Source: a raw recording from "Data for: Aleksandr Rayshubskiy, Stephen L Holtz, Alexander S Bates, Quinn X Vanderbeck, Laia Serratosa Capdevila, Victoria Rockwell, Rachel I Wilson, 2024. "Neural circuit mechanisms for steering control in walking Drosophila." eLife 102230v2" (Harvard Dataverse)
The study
The deposit holds 177 two-photon imaging trials of the central complex in living Drosophila, from four experimental and four control flies. Folder and file names suggest that pump puffs (presumably ATP) were meant to activate P-EN1 neurons through the ATP-gated channel P2X2, and that controls lack the P-EN1 driver; this is inferred.

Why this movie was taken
It is one of many similar trials, not chosen for what it shows, and may be uneventful. Inferred genotype: GCaMP6f in E-PG compass neurons, P2X2 in P-EN1 neurons. Top: green is channel 1 (inferred GCaMP6f, gamma 0.8); magenta is the red detector, source unknown. Bottom: green dF/F of the same field, black-red-yellow-white for 0 to 2.1; F is each pixel's 20th percentile, with the divisor floored in dim areas. 250 frames, 0.2421 s each, 0 to 60.5 s. Pulses on an unlabelled rig channel, inferred to be puffs, at 3.9, 16.4, 49.2 and 57.8 s; substance, dose and site are not recorded. Each frame averages 3 volumes of 16 planes (nominal 5 µm step), so depths overlap. Smoothed, no motion correction: brain movement can change dF/F. Neuropil not named and may leave the field; orientation and scale unknown; walking not shown.

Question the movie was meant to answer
Does green signal change over the trial, where, and does any change relate in time to the logged pulses?

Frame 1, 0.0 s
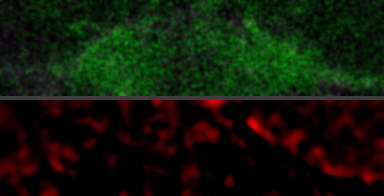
E-PG neurons, the presumed GCaMP6f carriers, form the fly's heading compass. In other work, each links a wedge of the ellipsoid body to a glomerulus of the protocerebral bridge, and recurrent excitation with broad inhibition confines their activity to one bump in the ellipsoid body, mirrored as a repeating pattern across the bridge. P-EN1 neurons receive E-PG input in the bridge, combine it with turning signals, and project back to the ellipsoid body one step offset, so the bump rotates as the fly turns; activating P-ENs excites E-PG neurons (PMC5440168). If P-EN1 cells here carry P2X2, puffed ATP should open this cation channel, depolarise them and push the E-PG bump to a new position, testing how the compass signal guides steering.

Now, before the first pulse, the labelled neuropil is at low baseline calcium. Two broad, dim lobes flank a weaker midline. This layout fits an ellipsoid body seen obliquely, with its central hole at the dim midline and its far arc at the cut-off edge, better than the thin bridge, though the neuropil is unconfirmed. No discrete bump stands out. dF/F is mostly near zero and patchy, with the most coherent rise along the outer margin of one lobe and its thin lateral extension. That may be mild activity in those E-PG arbors, but an edge-following signal could equally come from a slight brain shift.

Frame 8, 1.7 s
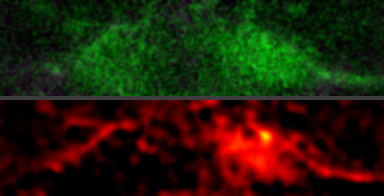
E-PG arbors in one lobe, the one with the lateral extension, appear to become active on their own: the lobe's interior brightens in both raw GCaMP6f and dF/F within a single frame, at 1.7 s, while the opposite interior stays near baseline. Such a fast rise fits a burst of spiking opening voltage-gated calcium channels, with calcium binding GCaMP6f within a fraction of a second. It comes about 2 s before the first logged pulse, so that pulse cannot be the cause; shifting compass activity is a plausible one. A one-sided rise is not the mirrored pattern expected across a whole bridge, so it may be an ellipsoid-body bump, or a bridge only partly in view.

Before this, thin dF/F lines strengthened along the outer margins of both lobes. That favours brain movement over the arbor activity I suggested earlier. The interior rise is harder to explain by sideways shift, but tilt or depth change remains possible, and one frame cannot show whether it lasts.

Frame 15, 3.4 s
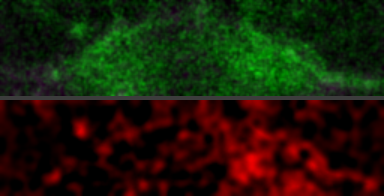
The E-PG arbors in the active lobe go through a brief calcium transient that ends before any pulse. dF/F in the lobe's interior climbs to a peak at 2.2 s, drops sharply by 2.4 s, then fades more slowly to a weak, patchy residue at 3.4 s. Once spiking falls, calcium is pumped out and leaves GCaMP6f; the slow tail, longer than the sensor's usual sub-second decay, probably means some firing continued.

The opposite lobe's margin line disappears by 1.9 s while this interior is still brightening, so the movement I suspected does not easily explain the transient, and real activity becomes more likely.

No matching rise appears in the opposite lobe, so a bump did not visibly jump there. Recurrent excitation normally sustains the bump, so it may have weakened, as reported in flies that stop walking, or moved out of view; late dF/F near the lobe's cut-off edge weakly hints at the latter. This gives a spontaneous benchmark for judging the 3.9 s pulse.

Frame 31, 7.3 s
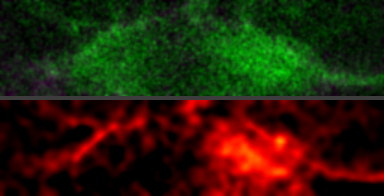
Calcium activity in the E-PG arbors shifts at the first pulse: it collapses in the previously active lobe and appears between the lobes, at the cut-off edge of the view. The residue still fills the lobe's interior at 3.9 s, then falls from a dF/F of about 0.4 to 0.1 in one frame, while the midline rises from near baseline to 0.5. The midline peaks near 1.2 at 4.6 s and is down to about a third by 5.8 s. Such an abrupt exchange fits a compass bump pushed to a new position by P-EN1 input, with broad inhibition silencing the old one; one site replacing another favours an ellipsoid-body arc. A spontaneous jump remains possible.

Fibres along the active lobe's outer edge brighten with the midline from 4.4 to 5.6 s, while the opposite margin stays dark. They probably belong to neurons recruited by the pulse.

At 6.6 s the brain shifts: dF/F drops along the lobe's outer margin and lateral extension and rises just beneath. By 7.3 s the original lobe's interior is broadly active again, more than the remaining edge lines would explain. The bump has perhaps returned as P-EN1 drive waned, or rotated with the fly's own turning; a single pulse cannot decide.

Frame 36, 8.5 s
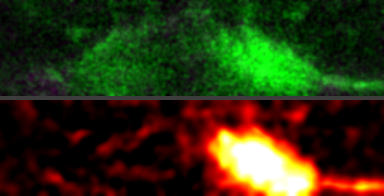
The E-PG arbors in the original lobe build the return seen at 7.3 s into a strong, compact bump. GCaMP6f and dF/F climb steeply from 7.3 to 7.8 s, so the neurons are probably firing in a sustained burst. By 8.5 s the active zone has narrowed slightly, though clipped dF/F hides the true peak. The opposite interior stays near baseline, as expected if recurrent excitation amplifies one E-PG group while broad inhibition restrains the others; the inhibition itself is not visible.

The lateral extension brightens with the lobe and stays elevated while the opposite margin line fades. This favours calcium in a connected neurite over the purely movement-based reading I gave it earlier, though some shift may contribute.

The steep rise starts more than 3 s after the 3.9 s pulse, late for direct ATP drive. A rebound of the displaced bump, or the fly's own turning or walking, is likelier, and this movie cannot separate them.

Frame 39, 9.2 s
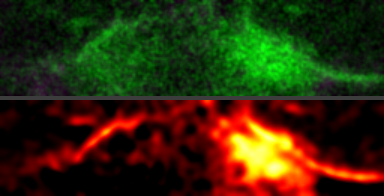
The E-PG bump is waning in place. GCaMP6f and dF/F in the active lobe's interior fall steadily from 8.5 to 9.0 s, while the opposite interior stays near baseline, so the bump shows no sign of jumping across. GCaMP6f normally loses much of its signal within a few tenths of a second once spiking stops, so this gradual, partial decline suggests that firing has weakened rather than ended. Recurrent excitation is perhaps still holding the same E-PG group active. No pulse falls here, so a change in the fly's own behaviour is a plausible cause.

At 9.2 s the brain itself moves: the lateral extension is displaced toward the lobes' outer side, and thin dF/F lines appear along both outer margins together. The opposite margin line is therefore probably not new calcium entry. The extension, though displaced, still carries a clear rise that is fading along with the lobe, as expected of a calcium-filled neurite serving the same neurons. The interior decline began before this shift, so it is probably real, though its patchiness at 9.2 s may not be.

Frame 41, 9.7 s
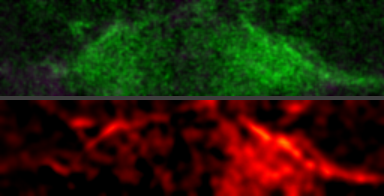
The E-PG bump is now collapsing in place. dF/F in the active lobe's interior roughly halves between 9.2 and 9.7 s, with raw GCaMP6f dimming too, a faster loss than the gradual wane before 9.2 s. That speed approaches the sensor's own decay, so firing has probably dropped sharply while calcium is pumped out. My earlier picture of recurrent excitation holding the same group active therefore fits less well from here.

A weak, diffuse elevation remains across the lobe, and no comparable dF/F rise develops in the opposite interior, so the bump shows no clear jump to another visible site. It may have lost amplitude, as reported when flies stop walking, or moved out of view. The last logged pulse was almost 6 s ago, making direct ATP drive an unlikely cause.

The outer margin and lateral extension now stand out against the fading interior; brain displacement probably contributes to those lines, so they say little about firing.

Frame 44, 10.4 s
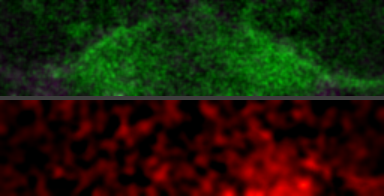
The E-PG bump continues to subside, now with less interference from movement. Thin dF/F lines along both outer margins and the lateral extension persist at 10.0 s, then fade together by 10.2 s. Such joint loss fits the brain settling back, not several neurites falling silent at once.

As the lines fade, the active lobe's interior looks fuller and slightly brighter than at 10.0 s, so its fall pauses from about 9.7 to 10.2 s. A low rate of E-PG firing probably continued for that half-second after the main collapse. By 10.4 s this interior has dimmed by nearly half without the margin lines returning, making reduced E-PG firing, followed by calcium clearance, the likelier cause, though a depth change remains possible.

The residue is strongest beside the cut-off edge, so the bump may be sliding out of view as well as weakening. The opposite interior gains only patchy, noise-like dF/F. No pulse falls here, so this decline is probably spontaneous or tied to unseen behaviour.

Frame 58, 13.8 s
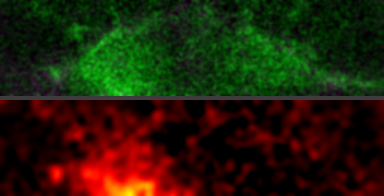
E-PG activity has moved to the opposite lobe, its first strong rise in this trial. The original lobe revives weakly at 11.7 s, so the decline I described at 10.4 s was not final, and then fades to near baseline by 12.6 s. A faint rise at the opposite lobe's cut-off edge at 13.4 s becomes, by 13.8 s, a broad increase in GCaMP6f and dF/F, strongest at that edge. The steep onset suggests a burst of firing and calcium entry. The filled interior, without a strong margin line and with the brain nearly still, argues against movement.

This lobe's earlier quiet therefore probably meant inactive E-PG neurons, not missing sensor. Between the lobes, a weak but steady midline elevation of about 0.3 dF/F runs from 10.7 to 12.6 s, after the original lobe has waned and before the opposite one rises. The handover therefore fits a weakened bump passing round an ellipsoid-body ring by way of the midline arc, perhaps partly out of view. P-EN neurons could drive this through natural turning: the last pulse was almost 10 s ago and the next is still 2.6 s away. Large relocations without a nearby pulse make any single post-pulse shift weaker evidence for ATP drive.

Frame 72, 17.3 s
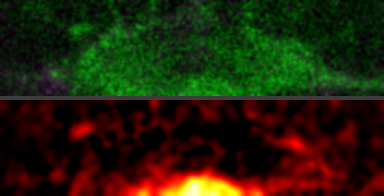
E-PG activity appears between the lobes again after a pulse, as it did after the first. Beforehand, the opposite lobe fires only in brief bouts: calcium falls by 14.3 s, rises again at 15.6 s and is much weaker at 16.0 s, so the 13.8 s handover was not sustained. After the 16.4 s pulse, two neighbouring foci at the cut-off edge are active at 16.8 s. By 17.3 s they form one intense bump nearer the midline, bright in both GCaMP6f and dF/F, while both lobe interiors stay low.

This bump peaks at almost the same place as the one after the first pulse, within a second or so and from different preceding activity, which strengthens the case for drive that I called undecided at 7.3 s. ATP probably depolarises P-EN1 cells, which excite particular E-PG arbors; recurrent excitation and broad inhibition could then consolidate one bump. A fixed target fits local drive better than a constant rotation. Still, two pulses could coincide with natural turning. The brain barely moves from 17.0 to 17.5 s, so displaced tissue is an unlikely source. The fibres along the original lobe's outer edge brighten again with the midline, as after the first pulse.

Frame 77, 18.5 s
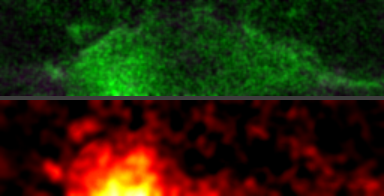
The E-PG bump leaves the post-pulse site and re-forms in the opposite lobe. Midline calcium stays strong at 17.5 s and weakens by 17.7 s. At 18.0 s a second focus beside that lobe is about as active, and by 18.5 s the lobe is intensely active in GCaMP6f and dF/F while the midline is nearly quiet. One group gaining as its neighbour loses fits recurrent excitation and broad inhibition moving a single bump. The two foci could mean a brief jump-like handover, or slow sensor decay trailing a smooth rotation.

This lobe was also active before the 16.4 s pulse, and the bump likewise returned to its earlier lobe after the first pulse. ATP drive may therefore displace the bump only briefly. In other work, flies whose visual heading cue is suddenly shifted make corrective turns back to their previous heading (PMC10881393), but walking is not shown here. The fibres along the original lobe's outer edge fade along with the midline bump while the brain hardly moves, so they more likely carried calcium in the midline-active neurons than a shift of the tissue.

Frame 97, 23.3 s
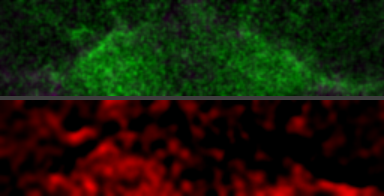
The E-PG bump peaks in the opposite lobe, then loses amplitude while staying roughly in place. GCaMP6f and dF/F are highest from 18.7 to 19.2 s and fall to well under half by 20.2 s, suggesting that firing falls and calcium is cleared. A weak, lobe-wide elevation then persists, recovers modestly at 22.6 to 22.8 s and dims again by 23.3 s. Lasting more than 3 s, it outlives GCaMP6f's usual decay, so low-rate firing, perhaps held by recurrent excitation, probably continues. In other work, the bump can weaken yet keep its position when a fly stands still, but a core sliding past the cut-off edge could look similar.

After both pulses, midline activity gave way to a strong bump in the previously active lobe, which waned within seconds. This may be a repeatable rebound, though two examples cannot exclude natural turning.

Margin lines at 20.9 and 21.6 s, and the displaced lateral extension at 23.3 s, suggest brain movement. The original lobe's weak edge signal at 23.3 s is therefore not convincing evidence of a new bump.

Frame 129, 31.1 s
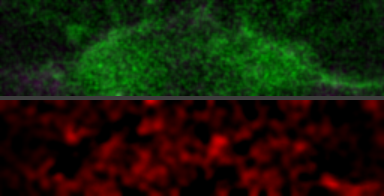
The E-PG compass goes quiet, but only after one more bout. At 24.1 s the opposite lobe's interior fills again to a dF/F of nearly 0.6, matching its 22.8 s revival, then fades through 24.5 s and reaches baseline by 25.0 s. Its E-PG neurons have probably dropped to low firing, with calcium then pumped out. Repeated bouts about a second apart suggest that the weakened bump I described was held in brief bursts rather than by steady recurrent firing.

A weak midline focus follows at 25.3 s and lingers at the cut-off edge to about 26.0 s, so the bump may have slid that way as it weakened. From then to 31.1 s no clear successor forms: dF/F is faint and patchy across both lobes and the midline, with only brief flickers. The bump may have fallen below what GCaMP6f can report, as it might in a resting fly, or it may lie beyond the cut-off edge. Low dF/F does not mean silence, because F already includes any resting activity.

Lines along both outer margins at 28.4 s largely fade by 29.9 s, which fits brain movement. With no pulse here, the decline is probably spontaneous or behavioural.

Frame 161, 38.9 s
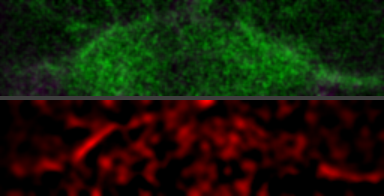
The E-PG compass stays mostly quiet, with one weak, short-lived rise in the original lobe. A patchy elevation across its inner part at 35.0 s, where GCaMP6f is also slightly brighter, strengthens to a dF/F of about 0.4 at 35.5 s, breaks up by 36.2 s and is gone by 36.7 s. This is probably a low-rate bout of E-PG firing too weak for recurrent excitation to build into a full bump.

Brain movement surrounds it: at 33.8 s dF/F rises along the outer parts of both lobes and falls in the tissue beneath, as expected if the brain shifts, and a margin line persists opposite at 35.0 s. By 35.5 s, when the interior is strongest, that line has gone and the elevation forms a compact patch within the lobe, so activity explains it better than displacement. At 38.9 s, signal along that margin and the lateral extension probably reflects displacement again.

With no pulse, this quiet could reflect a resting fly, and gives the 49.2 s pulse a cleaner baseline if it lasts.

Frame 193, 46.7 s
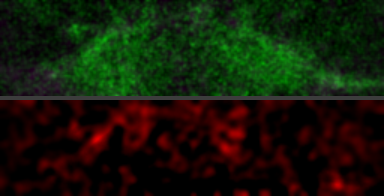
The E-PG compass stays quiet, with no lasting bump in either lobe or between them. Weak dF/F in the original lobe's interior, where GCaMP6f also looks slightly brighter, holds at about 0.25 from 39.9 to 40.6 s and is gone by 41.5 s. Lasting the better part of a second while the brain is nearly still, it is probably another low-rate firing bout that recurrent excitation failed to amplify.

The strongest signal, from 41.5 to 42.5 s, is brain movement. Thin lines brighten together along both outer margins and the lateral extension while the interiors and the midline stay low, then weaken by 42.8 s and largely vanish by 44.0 s. Calcium entry in a bump should instead fill a local group of arbors. Displacement without a logged pulse may come from the fly's own muscles, so the resting fly I proposed is less certain. It also shows that a large shift alone does not light up the midline site.

By 45.4 s dF/F is low almost everywhere, and at 46.7 s only faint patches and a weak margin line return. E-PG firing is therefore probably low shortly before the 49.2 s pulse, although activity beyond the cut-off edge remains unseen.

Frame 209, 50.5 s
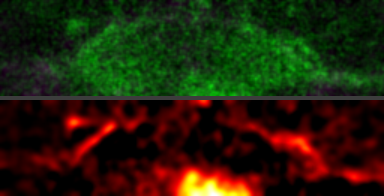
E-PG arbors between the lobes switch on after the third pulse, this time from a nearly quiet compass. Only a weak bout, below 0.3 dF/F, passes through the opposite lobe's lower part at 48.1 to 48.8 s and is fading by the pulse. The midline is near baseline at 49.3 s, just after the 49.2 s pulse. By 49.8 s calcium has risen in a broad band along the cut-off edge, reaching toward the opposite lobe. By 50.5 s that flank has dimmed and the midline core is intense in both GCaMP6f and dF/F, as expected if recurrent excitation and broad inhibition consolidate one bump.

All three pulses have now been followed by activity at this site, so pulse-linked drive is more convincing than coincidental turning. With at most a faint bump to rotate beforehand, ATP-driven P-EN1 input may instead seed one here, unless a bump was hidden out of view.

Both outer margins and the lateral extension brighten by 50.5 s as the brain is displaced. The midline had already neared its peak before that shift, and the larger one at 41.5 s left it dark, so movement is not the cause. The fibres along the original lobe's outer edge brighten more than that larger shift ever made them, as after the earlier pulses, so calcium in recruited neurons probably adds to this line.

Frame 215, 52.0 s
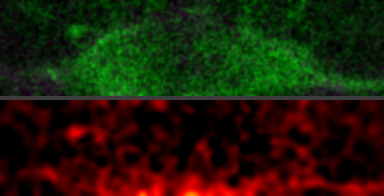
The post-pulse E-PG bump fades between the lobes without visibly moving into either one. Its core stays intense until 50.8 s, then GCaMP6f and dF/F fall over about a second, leaving a weak, broad band along the cut-off edge by 52.0 s. Firing is probably waning as ATP drive through P-EN1 cells declines and calcium is pumped out. The midline stays above half its peak for about 1.9 s, somewhat longer than the 1.4 s after each of the first two pulses. With no strong rival bump to take over, broad inhibition may have ended this one later, though it still was not sustained.

After both earlier pulses a lobe bump followed within a few seconds; none has formed by 52.0 s. If that sequence was a return to a previous heading, a quiet compass may have had none to restore, though it is early to say.

The margin lines also peak near 50.8 to 51.0 s and fade by 52.0 s as the brain settles back. Displacement may have added slightly to the peak, but midline calcium is clearly lower at 51.3 s than at 50.3 s with the brain in nearly the same position, so the decline is real.

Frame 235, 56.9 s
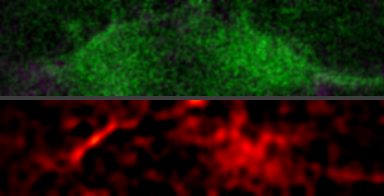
E-PG firing returns in the original lobe after another mostly quiet spell, about 1 s before the last logged pulse. The post-pulse band lingers at 52.7 s along that lobe's cut-off edge, so my 52.0 s note was too firm that activity did not move toward either lobe. It then persists weakly between the lobes, near 0.3 dF/F, until about 54.4 s and reaches baseline only by 54.9 s. Weak signal returns at the midline edge at 55.2 s and passes to the opposite lobe's lower part from 55.4 to 56.1 s. By 56.9 s GCaMP6f and dF/F rise broadly across the original lobe's inner interior. This order is no steady rotation; brief, unstable bouts may precede recurrent excitation rebuilding a bump.

Nearly 8 s after the third pulse, this is probably spontaneous rather than the quicker rebound seen twice before. The midline focus at 55.2 s also shows that this site can become weakly active without a pulse, at about a third of the strength seen after one.

A sharp margin line along the opposite lobe accompanies brain movement at 56.9 s. The filled interior favours calcium entry, but tissue shift may contribute, and the baseline for the 57.8 s pulse is no longer quiet.

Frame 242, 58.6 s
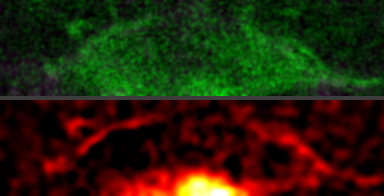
The E-PG bump relocates from the original lobe to the midline right after the fourth pulse. The weak rise at 56.9 s grows into a strong, lobe-wide bump by 57.1 s and persists to 57.8 s, so it was real E-PG firing, and I gave tissue shift too much weight there. In the frame after the 57.8 s pulse the lobe's dF/F falls by more than half while the midline rises to a similar level. By 58.3 s a broad midline band is intense in GCaMP6f and dF/F, and by 58.6 s its core is stronger while the lobe is near baseline.

The lobe loses calcium signal faster here than in any unprompted decline, as it did at the first pulse, so its firing probably stopped abruptly. ATP-driven P-EN1 cells exciting midline E-PG arbors, and recruiting broad inhibition against the old bump, would do this; frames a quarter of a second apart cannot show which came first.

All four pulses, from active or quiet starts, now precede midline activity at the same site within about a second, making coincidental turning unlikely. A non-specific puff effect is also less likely: one control fly lacking the driver shows no repeatable response to 17 pulses in two trials, although its own bumps come and go. Slight movement accompanies the rise.

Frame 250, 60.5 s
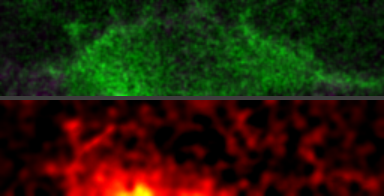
The E-PG bump leaves the midline about 2 s after the fourth pulse, this time for the opposite lobe. Midline GCaMP6f and dF/F stay intense from 58.8 to 59.3 s and shrink by 59.8 s, probably as ATP drive through P-EN1 cells wanes and calcium is cleared. By 60.3 s activity spans the opposite lobe's interior, with a slightly weaker focus still at the midline; by 60.5 s it centres on the midline side of that lobe. Recurrent excitation may be building the new bump while broad inhibition restrains the old one.

The original lobe held the bump before this pulse, so my 23.3 s suggestion of rebound to the previously active lobe now looks unreliable. A brief midline push followed by a variable destination fits better, with the fly's own turning perhaps setting where the bump goes.

The fibres along the original lobe's outer edge stay bright to about 59.5 s, although the brain has already settled by 59.0 s, and then fade with the midline bump. They therefore probably carry calcium in the neurons active there rather than showing movement. Recording ends before the new bump's persistence can be judged.

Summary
In other work, E-PG neurons hold heading as one calcium bump, sustained by recurrent excitation and broad inhibition, and P-EN1 neurons rotate it as the fly turns. Here GCaMP6f, presumably in E-PG arbors, showed mostly one active site at a time: either lobe, or the midline at the cut-off edge. The original lobe fired spontaneously near 2.2 s and held a strong bump from 7.3 s, peaking at 8.0 s, that waned by 10.4 s. After weak midline activity, the opposite lobe fired at 13.8 s. After the pulses at 3.9, 16.4, 49.2 and 57.8 s, midline calcium rose within about a second and stayed above half its peak for 1.4 to 1.9 s. It then gave way to the original lobe by 7.3 s, the opposite lobe by 18.5 s, no clear lobe bump by 52.0 s, and the opposite lobe by 60.5 s. The compass was mostly quiet from 26.0 to 46.7 s, with weak bouts near 35.5 and 40 s. One ring-shaped network, probably the ellipsoid body, fits these handovers and the dim central hole; other flies in this dataset show the ring more clearly, but the neuropil remains unconfirmed.

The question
Yes for where and when, mostly for why. GCaMP6f signal clearly changes in both lobes and between them. Midline activity follows every logged pulse (4.1 to 4.6, 16.8 to 17.3, 49.8 to 50.5 and 58.3 to 58.6 s), and no set of random times in this trial did as well, so it is pulse-related. Lobe bumps also arise without a nearby pulse (1.7 to 2.2, 13.8 and 56.9 s), so they are not reliably pulse-driven; the midline itself rose without one at 55.2 s, about a third as strongly. Brain movement does not explain the midline rise: the largest sustained shift, at 41.5 to 42.5 s, left the midline dark. Two trials from one control fly without the P-EN1 driver show no repeatable response to 17 pulses, although its E-PG bumps come and go, whereas one trial from each of two other experimental flies shows a rise at a fixed site after every pulse tested. ATP drive through P-EN1 cells is therefore the best explanation, and a mechanical puff effect or startle is less likely. Genotype and puff content are inferred, only one control fly was compared, and walking data are still needed.

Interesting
1. All four pulses are followed by activity peaking at nearly the same midline site, to within about a twentieth of the ring's visible width, whether a lobe was active or the compass was quiet. Puffed P-EN1 input may impose a fixed position rather than a fixed rotation. Fairly sure, though the true peak may lie beyond the edge. Test: move the pipette and image the whole neuropil.

2. At the first and fourth pulses, the original lobe loses its signal faster than in any unprompted decline, in the same frames in which the midline rises. Inhibition recruited by the new bump may stop the old one abruptly. Low to moderate confidence, from two events; the order is not resolved. Test: image faster, with motion correction, while blocking inhibitory ring or Δ7 neurons.

3. Fibres along the original lobe's outer edge brighten after every pulse and fade with the midline bump, even when the brain is still. They may be neurites of the E-PG cells recruited by the puff. Low to moderate confidence, as the structure is unidentified and also brightens with the original lobe. Test: trace these fibres in single labelled cells.

4. The compass stays weak for about 20 s, yet the third pulse evokes a midline bump that fades without a clear lobe successor. Recurrent excitation may depend on behavioural state, being too weak at rest to sustain a bump. Low confidence, since activity may be hidden beyond the edge. Test: record walking and deliver puffs during rest and movement.

